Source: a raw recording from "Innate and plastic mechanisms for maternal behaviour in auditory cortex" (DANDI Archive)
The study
Mouse pups away from the nest emit ultrasonic distress calls, and virgin females can learn to retrieve them while co-housed with a mother and litter. The authors imaged calcium in excitatory or inhibitory neurons of female auditory cortex during pure tones, pup calls and tempo-morphed calls, to ask how much sensitivity to calls is innate and how experience and oxytocin shape it.

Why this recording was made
It is one of many in the collection, not chosen for what it shows, and may be uneventful. The mouse is a pup-experienced (co-housed) C57BL/6 virgin female; left auditory cortex, in vivo. Two-photon imaging of a calcium indicator (type not recorded) in excitatory neurons; a cell brightens as calcium rises with firing. Pup calls morphed in tempo (changed interval between syllables) were played; sound times are not stored, so brightening cannot be matched to a sound. One grey panel, 232 frames about 0.26 s apart, 0-59.14 s, from raw frames 160-393 of 1220. Three-frame running mean (0.8 s) blurs fast changes; slight spatial smoothing; fixed contrast, gamma 0.7; enlarged 1.5-fold. No motion or bleaching correction. Scale not recorded; the picture may be rotated or mirrored.

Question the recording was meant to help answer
How do excitatory neurons in the auditory cortex of a pup-experienced female respond to pup calls with different intervals between syllables?

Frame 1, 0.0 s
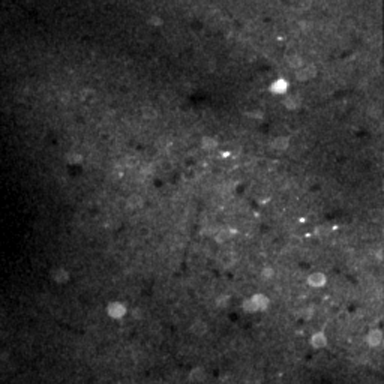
Excitatory neurons of the left auditory cortex are seen here in a living, pup-experienced female, embedded in a haze of labelled dendrites and axons (neuropil). Sound reaches these cells through the thalamus and through other cortical neurons. When a neuron spikes, voltage-gated channels admit calcium, which binds the indicator and brightens the cell; in other recordings such signals rise quickly and decay over roughly a second. Local inhibition, unlabelled here, normally keeps responses sparse and shapes timing. The experiment asks whether these neurons respond only to pup calls with a natural rhythm or also to calls with shortened or lengthened gaps between syllables.

At this moment, most somata are barely brighter than the neuropil, while a handful stand out. Several are rings with dim centres, as expected when the indicator is kept out of the nucleus; one sends a thin process, probably a dendrite, from its soma. Other bright cells look filled, which may mean high calcium, indicator in the nucleus, or a focal plane that misses the nucleus. The tiny intense spots could be neurites cut in cross-section or autofluorescent granules. Dark gaps are probably vessels and unlabelled cells. One frame cannot separate firing from strong expression, so this serves as a reference, not a proven resting state.

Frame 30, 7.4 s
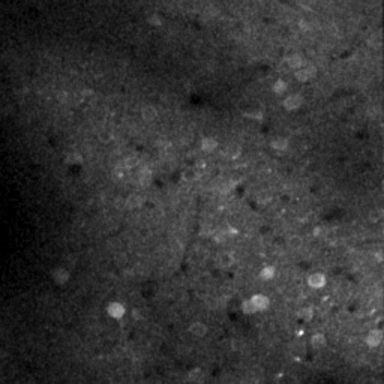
The excitatory neurons are firing sparsely and mostly at different times. The brightest soma at the start was catching the tail of a calcium transient: it fades mostly within about 2.6 s, as pumps and exchangers clear calcium after spiking stops, while neighbouring somata hold steady. A ring-shaped neuron on the opposite side of the field brightens from about 1.3 s, peaks near 2.3 s and has lost about half of that rise by 4.9 s. A third, near the steady bright ring cell, rises from 4.9 s, peaks near 5.5 s with a short process and fades slowly. The filled soma brightens by almost half near 4 s, so it fires too; only the adjoining pair stays nearly constant, which strong expression could explain.

The tiny spots behave like active neurites, not autofluorescent granules. Two flash from about 2.6 s, three others slightly later, around 3.3 s, and only those three flash again at 5.9 s, so they probably belong to at least two neurons. The neuropil, pooled axons and dendrites of many cells, also swells by about a tenth across the field near 0.8 s, unlike the scattered somata. This could be sound or spontaneous activity; without sound times, neither can be assigned.

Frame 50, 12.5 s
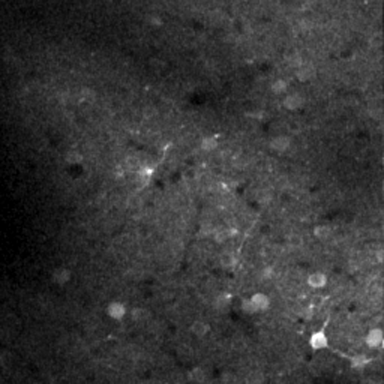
Two neighbouring excitatory neurons fire strongly but on different schedules. The one at the field's edge brightens by 8.2 s, peaks around 9.0 s with calcium filling its soma and proximal dendrites, then loses half its signal by 11.3 s, probably after a burst. Its neighbour brightens in three bouts, near 8.2, 10-10.8 and 12.5 s, the last strongest and extending into its dendrites, probably through back-propagating spikes. One dendrite runs to a fainter body that brightens in step with this neuron, perhaps a second soma sharing its input or a thick part of its own tree. A dim ring cell lights briefly at 9.2 s. The soma active from about 5 s brightens again at 9.0 s and then fades.

At 12.5 s the neighbour's bout coincides with a bright spot bearing branches, a separate thin, straight process and a spot beside the adjoining pair. The first is probably a dendrite of a neuron centred outside this plane; the process could belong to the cell beside the pair. The neuropil brightens across the field in the same second, so widely shared input, perhaps a sound or a spontaneous population event, is likely. Distant somata barely change and the steady ring cell keeps its outline, which argues against a focus shift as the main cause.

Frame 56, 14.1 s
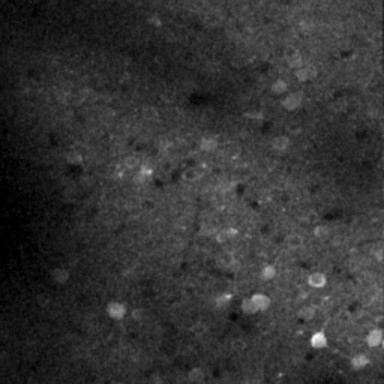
The shared burst of activity is ending, and calcium clears from the thin processes before the somata. The strongly active neuron peaks around 12.8-13.1 s; its dendrites then fade markedly by 13.6 s, while its soma is still bright at 14.1 s. Thin dendrites have more membrane per volume, so pumps and exchangers probably empty them faster. The branched spot and the separate straight process fade over the same second, consistent with a brief common event rather than sustained firing.

The event reached further than these cells. The spot in the soma beside the adjoining pair, a faint soma between the active neuron and the steady ring cell, and the central soma all peak at 12.8-13.3 s, and the neuropil swells across the field and then returns to its earlier level by 13.8 s. The steady ring cell keeps its dim nucleus throughout, so refocusing probably contributes little.

Other neurons follow separately. A small ring cell is clearest near 13.1-13.3 s, then weakens, and a filled soma beside the steady ring cell brightens from 13.8 s; it is the one that peaked near 5.5 s. Its rise while the burst fades suggests different inputs or a delayed response.

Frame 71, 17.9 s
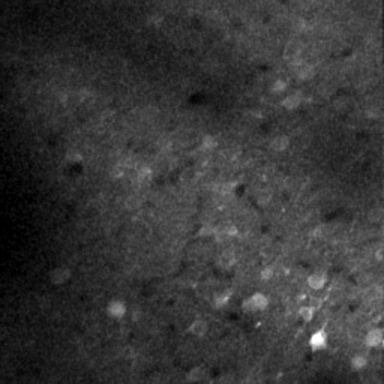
The strongly active neuron fires another bout after a lull, while different excitatory neurons take a turn in between. The active soma stays bright until about 15.4 s, weakens by 15.9 s and is still moderate at 16.6 s. By 17.4 s calcium has surged through its soma and thick proximal dendrite, probably after renewed burst firing, and it remains high at 17.9 s. The soma that was brightest at the start of the recording fires weakly at 15.1 s, and the soma beside the adjoining pair flares at 15.9 s, losing half its rise by 17.2 s, so these cells are not simply driven together.

Tissue movement complicates the timing: at 15.9 s the steady ring cell loses its dark nuclear centre, and the active neuron's dendrite disappears, so part of that dip is probably a focus shift. The fainter body reached by its other dendrite dips and recovers in step with it again. At 17.9 s, a small ring cell and a string of puncta near the active dendrite become clearer. They could be newly active or newly in focus, because the steady ring cell again looks partly filled.

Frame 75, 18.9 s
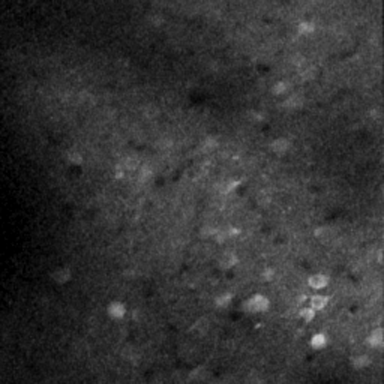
A third excitatory neuron and the small ring cell fire together in the active cluster as their strongly firing neighbour winds down. The third neuron lies between the steady ring cell and the small ring cell and had lit briefly in the shared burst near 13 s. It is barely outlined at 17.9 s, peaks at 18.4 s in step with the small ring cell, and by 18.9 s is a fading but clear ring around a dim nucleus, with a short process at one corner. The neuropil around the cluster brightens with them, more than elsewhere in the field, so shared local input is likely. Meanwhile, the strongly active soma dims steadily and its dendrite disappears, as expected when calcium is cleared after a burst.

Focus movement contributes again: the steady ring cell regains its dark nucleus by 18.7 s, as a process beside a dark gap, probably a vessel, also appears. A distant soma brightens by almost half at 18.9 s, more than its neighbours, so it is probably firing. The third neuron's rise begins before the refocusing, favouring real calcium entry plus improved focus. The puncta string runs along its edge, so those puncta probably belong partly to this cell, not just to the active neuron's dendrite.

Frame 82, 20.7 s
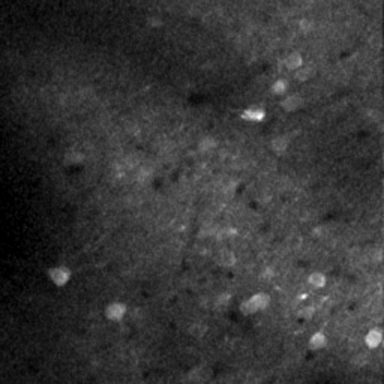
Activity passes to a widely scattered set of excitatory neurons in sequence. The neuron at the field's edge, last strongly active around 9.2 s, rises from 19.5 s, is intensely bright at 20.0-20.2 s, and is easing by 20.7 s, probably after a burst. Across the field, the soma that was brightest at the start of the recording flares again at 20.0-20.2 s and is already fading. A streaky, elongated structure nearby follows from 20.2 s, probably a dendrite or a grazed soma, and a soma on the far side brightens from 20.5 s. The strongly active neuron of the earlier bouts also rises again by 20.7 s. These staggered onsets suggest separate inputs or delayed network recruitment rather than one synchronous volley of somata, though an unseen sound could trigger several of them.

The third neuron's ring fragments between 19.5 and 20.0 s while the steady ring cell changes shape and a linear dark gap, probably a vessel, emerges. The plane has therefore moved, so the third neuron's loss is not purely calcium clearance. The stepwise, selective brightenings are harder to explain by focus alone. A punctum beside the cluster also flares by 20.7 s without the ring cells next to it brightening; the strongly active neuron a little farther away could be its source.

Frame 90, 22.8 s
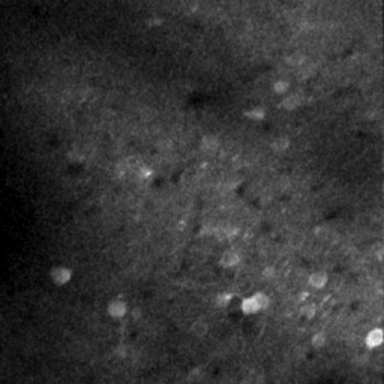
One burst of activity winds down and another begins in different excitatory neurons. The far-side soma and the streaky structure peak at 21.0-21.2 s, and the soma sends out a faint dendrite then. At the same moment the neuropil brightens across the whole field, by about a tenth over its level at 20 s, so scattered somatic firing rides on a wider rise in input or in activity outside this plane. The somata decline afterward, as expected when calcium is cleared, while the flashing punctum drops sharply by 21.5 s, again faster than the somata. The streaky structure now looks like a compact body with a tapering process, favouring a grazed soma over an isolated dendrite.

By 22.5 s one member of the adjoining pair flares while its partner barely changes, and a small part of the soma across the dark gap brightens too. The edge neuron also rises for a second bout, keeping a dimmer nucleus, and at 22.8 s the spot that bore branches at 12.5 s lights up again, this time alone. Overlapping onsets suggest shared input, possibly sound. Sharper dark gaps and emerging processes indicate a focus shift, but it cannot easily explain such unequal brightening within the pair. This flare shows that strong expression alone does not account for the pair's brightness.

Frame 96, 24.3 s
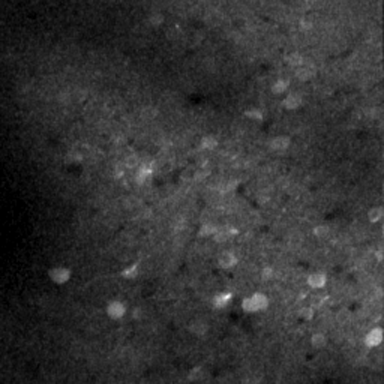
Calcium clears from one member of the adjoining pair while the neuron across the dark gap takes over, so these close neighbours peak in sequence. The flaring member falls to its partner's level by about 23.6 s. The neuron across the gap brightens through 23.0-23.6 s and stays bright, most strongly on one side, which probably reflects how the plane cuts the cell. The edge neuron fades more slowly, and its nucleus becomes less distinct.

A long, thin process passing beside a ring cell appears at 23.0 s, is clearest at 23.3 s and has gone by 24.1 s. It follows much the same path as the straight process of 12.5 s, points toward the neuron across the gap, and on both occasions that neuron brightened with it. It is probably that neuron's dendrite carrying a brief calcium transient, not one of the ring cell's.

From 24.1 s, a compact soma with tapering processes emerges near the filled soma, reaching nearly three times its resting level, so it is probably firing; a faint ring cell appears at the edge at 24.3 s. Focus drift may contribute to the latter, since the dark gap changes shape and the filled soma's process vanishes. The opposite changes within the pair are better explained by real activity.

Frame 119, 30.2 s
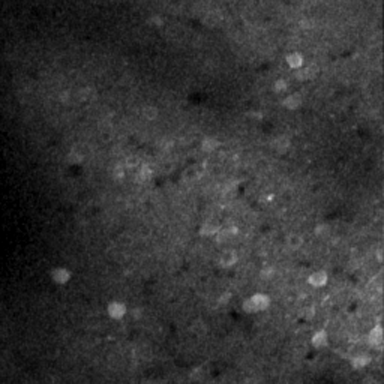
After a quieter stretch, excitatory neurons near the field's edge and elsewhere become active together. Between 29.2 and 30.2 s, the strongly active neuron of the earlier bouts brightens again after a brief flare at 25.1 s. Its dendrite reappears, running to the fainter body that has brightened in step with it before, so the two may share input or be parts of one tree. Surrounding neuropil brightens as well. A distant soma, the far-side soma and an isolated punctum join in the same interval, suggesting shared input, perhaps a sound or a spontaneous population event. The edge neuron narrows and gains a process, so a focus shift probably contributes, although the steady ring cell keeps its dim nucleus.

Before this, the filled soma fires briefly, brightening by about half at 25.6 s. The neuron across the dark gap dims, partly recovers at 27.1 s and fades by 29.2 s, as calcium clears between bouts. The compact soma with tapering processes fades by 26.4 s. The branched spot of 12.5 s, within a distant cell cluster, flares strongly again at 27.1-28.2 s, then weakens. Thin processes near the pair show only around 28.2 s; those could be brief dendritic or axonal calcium signals, or a passing change in focus.

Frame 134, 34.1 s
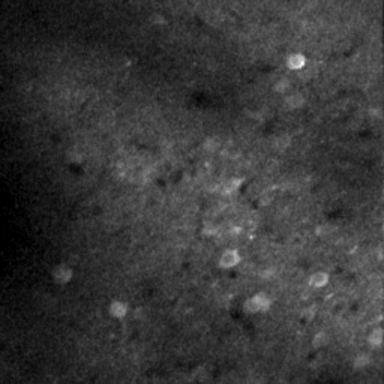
The edge group's activity ends, a neuron fires briefly alone, and then a wave of neuropil activity begins across the cortex as a few somata join in. The soma that led the edge group is still bright at 30.7 s but clearly dimmer by 31.5 s, and the body linked to it fades more slowly as calcium is cleared. The isolated punctum is gone by 31.5 s, and the distant soma has faded into the neuropil by about then.

At 32.3 s, the small ring cell that fired near 18 s lights up with processes at opposite poles, then is faint by 32.8 s and nearly gone by 33.3 s. Calcium in soma and dendrites together suggests a short burst with back-propagating spikes, though a focus shift could have exposed the dendrites.

By 34.1 s, the neuropil throughout the field is about a tenth brighter than a second earlier, while the steady ring cell is unchanged, so neither stronger illumination nor that cell's focus explains it. In other cortex, neuropil signals pool the axons and dendrites of many cells and are coherent over hundreds of micrometres (PMC5519560). The distant soma flares much more than before while its neighbours barely change; a ring cell, a patch beside a dark gap and a punctum brighten too. Widespread input, perhaps sound, could therefore reach everywhere yet drive only a few somata to fire.

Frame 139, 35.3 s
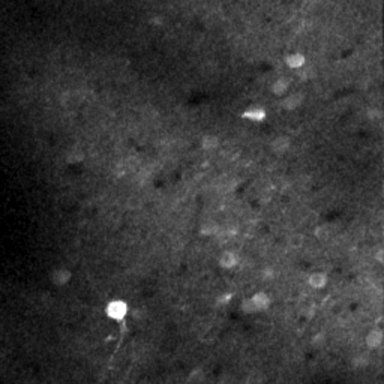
The neuropil wave crests at 34.3 s and the activity hands over again as the filled soma fires hard. The neuropil peaks at about a fifth above its level at 33 s, in every part of the field, so input or out-of-plane activity is broadly synchronous even though the somata are not. The filled soma, which had shown only two modest transients before, changes little through 34.8 s, becomes a bright ring at 35.1 s and is intensely bright at 35.3 s, as calcium also lights its long, thin dendrite. This is probably a burst with back-propagating spikes. The dimmer centre at 35.1 s fits indicator concentrated in the cytoplasm, though display saturation hides the nucleus afterward. A spot beside this dendrite brightens from 34.3 s, well before the soma, so it probably belongs to another neurite.

The elongated, tapering body that fired near 21 s, probably a grazed soma, starts earlier, at 34.6 s, and stays bright, while a spot in the neuron across the dark gap from the pair follows from 35.1 s. These staggered starts within one wide rise suggest that each cell reaches threshold at its own time, or is driven through different routes. The ring cell and the patch beside the dark gap fade; faint somata emerging elsewhere suggest that focus change contributes.

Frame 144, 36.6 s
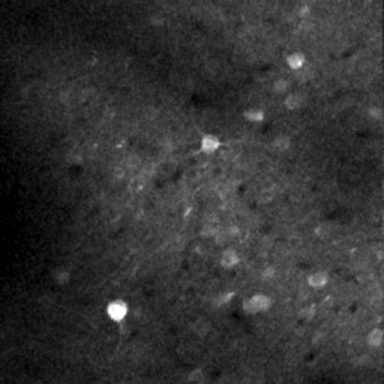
A previously quiet excitatory neuron near the centre of the field begins to fire as the filled soma's burst winds down. It is only a faint outline through 35.8 s, rises slightly at 36.1 s, then jumps by 36.4 s and is still climbing at 36.6 s, with thin processes extending from several sides. These are probably basal dendrites of a pyramidal neuron lying in the imaging plane, filled with calcium by back-propagating spikes. The soma was already faintly in view, so firing explains the jump better than refocusing does. It starts just as a second field-wide brightening of the neuropil, which peaks near 35.8 s, is falling, so it may be a late responder to the same widespread activity.

The filled soma still saturates the display, which hides any early decline, but its dendrite fades after 35.8 s, again clearing before the soma. The grazed, tapering soma dims as well. A punctum flares from 35.6 s and weakens by 36.4 s, while a short rod brightens from 36.1 s. The punctum starts before the central soma, so it probably belongs to another neuron; the rod's origin is unclear, and focus change may contribute.

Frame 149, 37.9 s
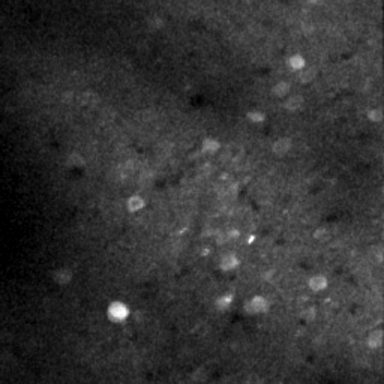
The central neuron's burst ends as another excitatory neuron responds for the second time. The central soma peaks at 36.9 s, drops clearly at 37.1 s and is only modestly above the neuropil by 37.9 s. Its basal dendrites fade by 37.4 s, as expected if spiking stopped and calcium was cleared, fastest from thin processes. The filled soma decays far more slowly, perhaps because its burst was larger or firing continues.

A ring cell not discernible at 37.1 s appears faintly at 37.4 s and strengthens through 37.9 s, its dim nucleus marking indicator confined to the cytoplasm. It is the ring-shaped neuron that was active near 2-4 s and has been silent for over half a minute. A short, intense spot, which had flashed more weakly at 34.3 s, flares from 37.4 s over the same period. It is probably a dendritic segment, and the shared timing hints at common input, without showing that the two are connected.

The tissue also jumps sideways here, its largest displacement so far, peaking at 37.9 s, and faint somata emerge near dark gaps. A change of plane may therefore help hide the central dendrites, but the ring cell reaches the same brightness as in its first response, so its rise is mainly calcium.

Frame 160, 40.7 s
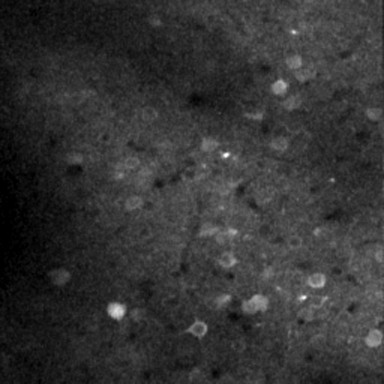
The last responses die away through a quiet stretch, and then a new scattered group of excitatory neurons becomes active. The ring cell that appeared at 37.4 s weakens from 38.4 s and is only a faint outline by 39.7 s, while the intense dendritic spot has almost gone by 39.4 s, again clearing faster than a soma. The filled soma is still bright more than 5 s after its burst. The distant soma that flared at 34.1 s was also slow, holding a plateau until about 38.7 s before fading, so both probably kept firing at a lower rate or hold calcium unusually long.

Neurites lead the new activity: one punctum appears by 39.7 s and two more by 40.2 s. By 40.7 s, the soma that was brightest at the start of the recording flares again without its neighbours, which favours real firing. A punctum near it that was also bright at the start is one of the leading three, so the two may share input or belong together. The ring cell last seen at 9.2 and 17.9 s lights up with tapering processes, probably dendrites, in the same half-second, along with a punctum beside a thin process. Shared input, perhaps sound, could link them. A sharper vessel-like gap shows that the plane also shifted slightly, but the ring cell's steep rise favours firing.

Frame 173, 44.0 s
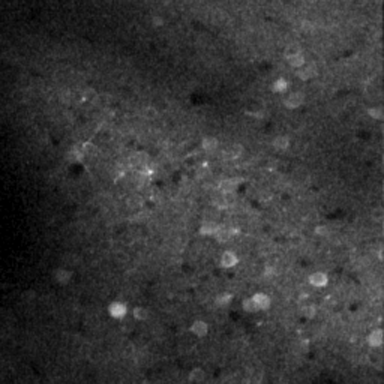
Two excitatory neurons finish strong bursts, the scattered group falls quiet, and activity then appears in another part of the field. The soma that flared at 40.7 s saturates the display by 41.2 s and declines over about two seconds. The ring cell peaks near 41.2 s, as calcium fills several long dendrites, probably through back-propagating spikes. Those dendrites have largely gone by 41.7 s, again ahead of the soma, which stays visible as it dims. The leading puncta fade first, while one near the steady ring cell peaks with the two somata.

After a lull near 42.5-43.0 s, thin processes beside a vessel-like gap emerge by 43.5 s. By 44.0 s, intense puncta there brighten without any soma among them flaring; one is the branched spot that lit at 12.5, 23 and 27 s. The neuropil brightens across the field, but about twice as strongly around these puncta as around the edge neuron, perhaps as input arrives mainly there or cells outside this plane fire. A newly clear ring beside the filled soma shows that focus shift may contribute.

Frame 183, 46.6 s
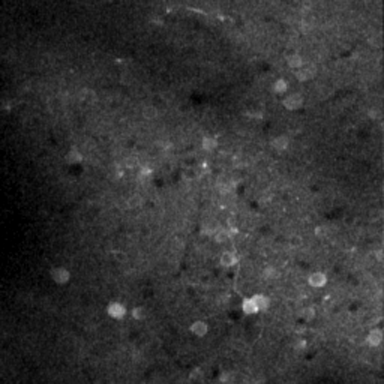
The neurite activity peaks, recurs and fades, then one member of the adjoining pair fires strongly. At 44.5-44.8 s, a bright, continuous process joins two of the bright structures, the branched spot and a short rod, while a nearby spot swells and a streak beside a dark gap lights up. The branched spot, the rod and a punctum beside the central soma had also lit together near 12.8 s. The join suggests that spot and rod lie on one branch, probably a dendrite of a neuron outside this plane, and the repeat suggests that the group shares input or belongs to one or a few cells. The shaft is nearly gone by 45.8 s, but the branched spot rises a second time then, so its persistence reflects renewed activity rather than slow clearance. A separate punctum near the field's edge is bright from 44.5 to 46.1 s. Somata take part too: the ring cell that burst at 41.2 s and the far-side soma brighten again near 45.5 s.

By 46.6 s, the pair's dimmer member has overtaken its partner, and a long process is traceable from its soma past a ring-shaped neighbour. This is probably a dendrite filled with calcium by back-propagating spikes, although an axon is possible. A distant beaded neurite appears at the same time, which may reflect common input. Some focus shift contributes, as a nearby soma fades from view.

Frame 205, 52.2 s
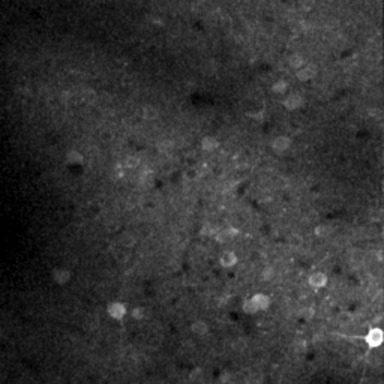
Long neurites flash, the cortex passes through a quieter stretch, and then one excitatory neuron at the field's edge fires very strongly. At 46.9-47.6 s a long, straight process lights across the middle of the field with no soma flaring along it, and another runs toward the central soma. These are probably dendrites or axons of neurons outside this plane, carrying a brief calcium transient. The active member of the adjoining pair loses its own long process by 47.6 s and is dimmer than its partner by 49.4 s, again clearing calcium from the neurite before the soma. The distant beaded neurite is also gone by 47.6 s.

Around 49.4 s a small, brief event follows: the edge neuron brightens by about half, the neuron across the dark gap and a punctum flash on either side of the pair, and the ring cell that burst at 41.2 s brightens again. Most of this has faded by 50.4 s, so it could be weak shared input.

Between 51.2 and 52.2 s the edge neuron becomes intensely bright, and several dendrites light up, one of them long. This is probably a burst with back-propagating spikes; its nucleus stays dimmer, consistent with largely cytoplasmic indicator. The pair and the bright ring cell nearby keep their shapes, so refocusing cannot explain it. A thin process and puncta near that ring cell also appear, perhaps from other neurons sharing the input.

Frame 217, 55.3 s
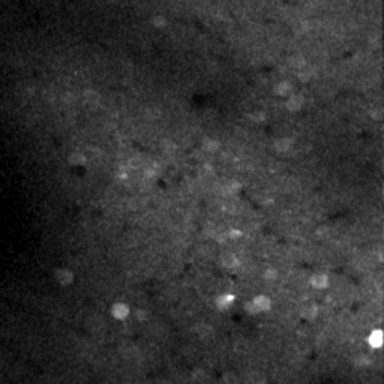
The edge neuron's burst peaks and winds down while the neuron across the dark gap from the adjoining pair begins to fire. The edge soma saturates the display by 52.7 s, hiding its nucleus, and its dendrites are thickest then. They fade steadily from 53.3 s and are nearly gone by 54.8 s, while the soma remains saturated, again fitting faster calcium clearance from thin processes.

Across the dark gap, a small spot lights up at 54.3 s. By 54.8 s much of that neuron is bright, most intensely on the side facing the pair, and it stays so at 55.3 s. A thin, curved process beside a nearby ring cell shows at 54.3-54.8 s, then vanishes. It is probably this neuron's dendrite, rising from the intense side, because a process on much the same path accompanied its brightening near 12.8 and 23 s. The pair hardly changes, so local recruitment is selective. At 55.3 s the tissue jumps sideways and two ring cells lose their dark nuclei, so a focus shift may have helped hide the process.

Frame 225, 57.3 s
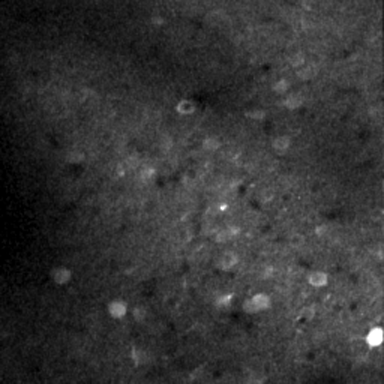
The neuron across the dark gap stops firing as activity passes to neurites and then to a previously hidden excitatory neuron. Its intense side dims from 55.8 s as calcium is cleared, while the adjoining pair stays steady. The edge neuron's dendrite reappears by 56.1 s, then weakens. This could be a second round of spikes, but the soma is still saturated and cannot confirm it.

Around 56.1-56.3 s several neurites light up together: a long, thin process below a ring cell passes a faint soma, short rods appear beside a linear dark gap, and the branched spot of earlier events flashes again. The long process loses its far half by 56.6 s and the rest by 57.1 s. It is probably a dendrite or axon with brief calcium entry, and no soma along it brightens with it. The far-side soma and a faint, star-shaped structure near the filled soma also brighten from 55.6-55.8 s.

By 57.1 s a punctum that was faintly visible flashes, and a ring cell beside a large dark gap appears, stronger by 57.3 s. Their shared timing hints at common input. The steady ring cell's returning nucleus and the dark gap's changed shape show that the plane is recovering from its jump, which may help expose the neurites and new ring cell.

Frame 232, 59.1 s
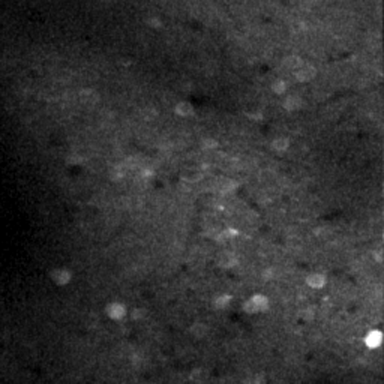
The last volley winds down as the recording ends. The flashing punctum falls sharply by 57.9 s and is faint by 58.4 s, whereas the ring cell by the large dark gap stays bright until about 58.6 s before dimming, again fitting faster calcium clearance from a neurite than a soma. The branched spot flashes once more near 58.1 s, soon after its previous flash, and then fades. A compact spot between the punctum and the steadier ring below it looks clearer at 59.1 s, but it was slightly brighter near 56.3 s, when the tissue was displaced the same way, so movement of the plane probably explains it.

The edge neuron still saturates about half its area nearly seven seconds after its burst, down from almost all of it near 53 s. After its burst at 9 s it had lost half its signal within about 2.3 s, so it is probably still firing or clearing a much larger calcium load this time; its dendrite is faint by 58.4 s. Two adjoining faint rings emerge as a ring cell near the pair and several puncta fade, so focus has shifted again and probably exaggerates the ring cell's loss. Somatic firing stays sparse and staggered, but without sound times, tuning to syllable interval remains unresolved.

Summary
Excitatory neurons of the auditory cortex fire when thalamic and cortical input outweighs local inhibition. The resulting calcium entry brightens the indicator. Throughout this minute, somatic firing was sparse and passed between different cells. The neuropil, by contrast, rose and fell across the whole field together, near 0.8, 12.8, 21, 34.3 and 35.8 s, most strongly by about a fifth at 34.3 s. In other cortex, neuropil is likewise more coherent over distance than somata (PMC5519560). The soma brightest at 0.0 s had mostly faded by 2.6 s and fired again at 15, 20 and 41 s. Two neighbours burst on different schedules (8-18 s), and two more joined at 18.4 s. Scattered groups followed near 20, 22.5, 30, 34 and 40.7 s, and the filled soma and central neuron fired in succession (35.3 and 36.6 s). Near 44-46 s, neurites lit up with few somata. The edge neuron burst at 51-52 s and was still partly saturated at 59.1 s. During strong bursts, calcium often filled dendrites too, probably through back-propagating spikes, and usually left them before the soma, as expected from their greater membrane area per volume. Repeated focus shifts make some appearances and losses uncertain, but selective flares beside unchanged neighbours are probably real activity.

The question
This movie does not answer the question. It shows that excitatory neurons in this pup-experienced female are active during a session with tempo-morphed calls, and that different neurons are active at different times (18.9, 34.1, 44.0 and 59.1 s). The field-wide neuropil rises and the groups brightening near 12.5, 30, 34 and 40.7 s could be call responses, but spontaneous population events would look the same, and neuropil rises of similar size occur in a recording of this mouse during pure tones. Without sound times, no transient can be assigned to a syllable interval, and the 0.8 s averaging would blur locking to individual syllables. One animal, with no inexperienced comparison, also cannot show what experience changed. Stimulus times and repeated presentations of each interval are needed.

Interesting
1. Calcium persists unevenly. The edge neuron stayed at least partly saturated for nearly seven seconds, although it had lost half its signal within about 2.3 s after its burst at 9 s. The filled soma stayed bright for more than five seconds and a distant soma held a plateau for about four. Because the same neuron can clear faster, continued firing or a larger calcium load is likelier than a permanently slow cell. The difference is fairly certain, its cause is not; saturation hides part of the decay. Simultaneous cell-attached recording and imaging would separate these.

2. Neurites flash in groups that recur. A branched spot, a rod and a punctum lit together at 12.8 and again at 45 s, when a shaft joined the first two; the spot also flashed alone near 23 and 27.6 s. They may be dendrites of out-of-plane neurons, local dendritic events or axons. I am fairly sure the signals are real, unsure of their origin. Fast volumetric imaging with sparse labelling could trace them to somata.

3. Close neighbours fire separately: one member of the adjoining pair peaked about 0.8 s before the neuron across the dark gap (22.8 and 23.6 s), but that order did not repeat. The gap neuron fired without the pair at 15.9 and 55 s, and the pair member without it at 46.9 s. This could reflect different tuning, inputs or local inhibition. I am moderately confident, given focus shifts. Motion-corrected repeats with timed calls, then silencing of interneurons, would test it.

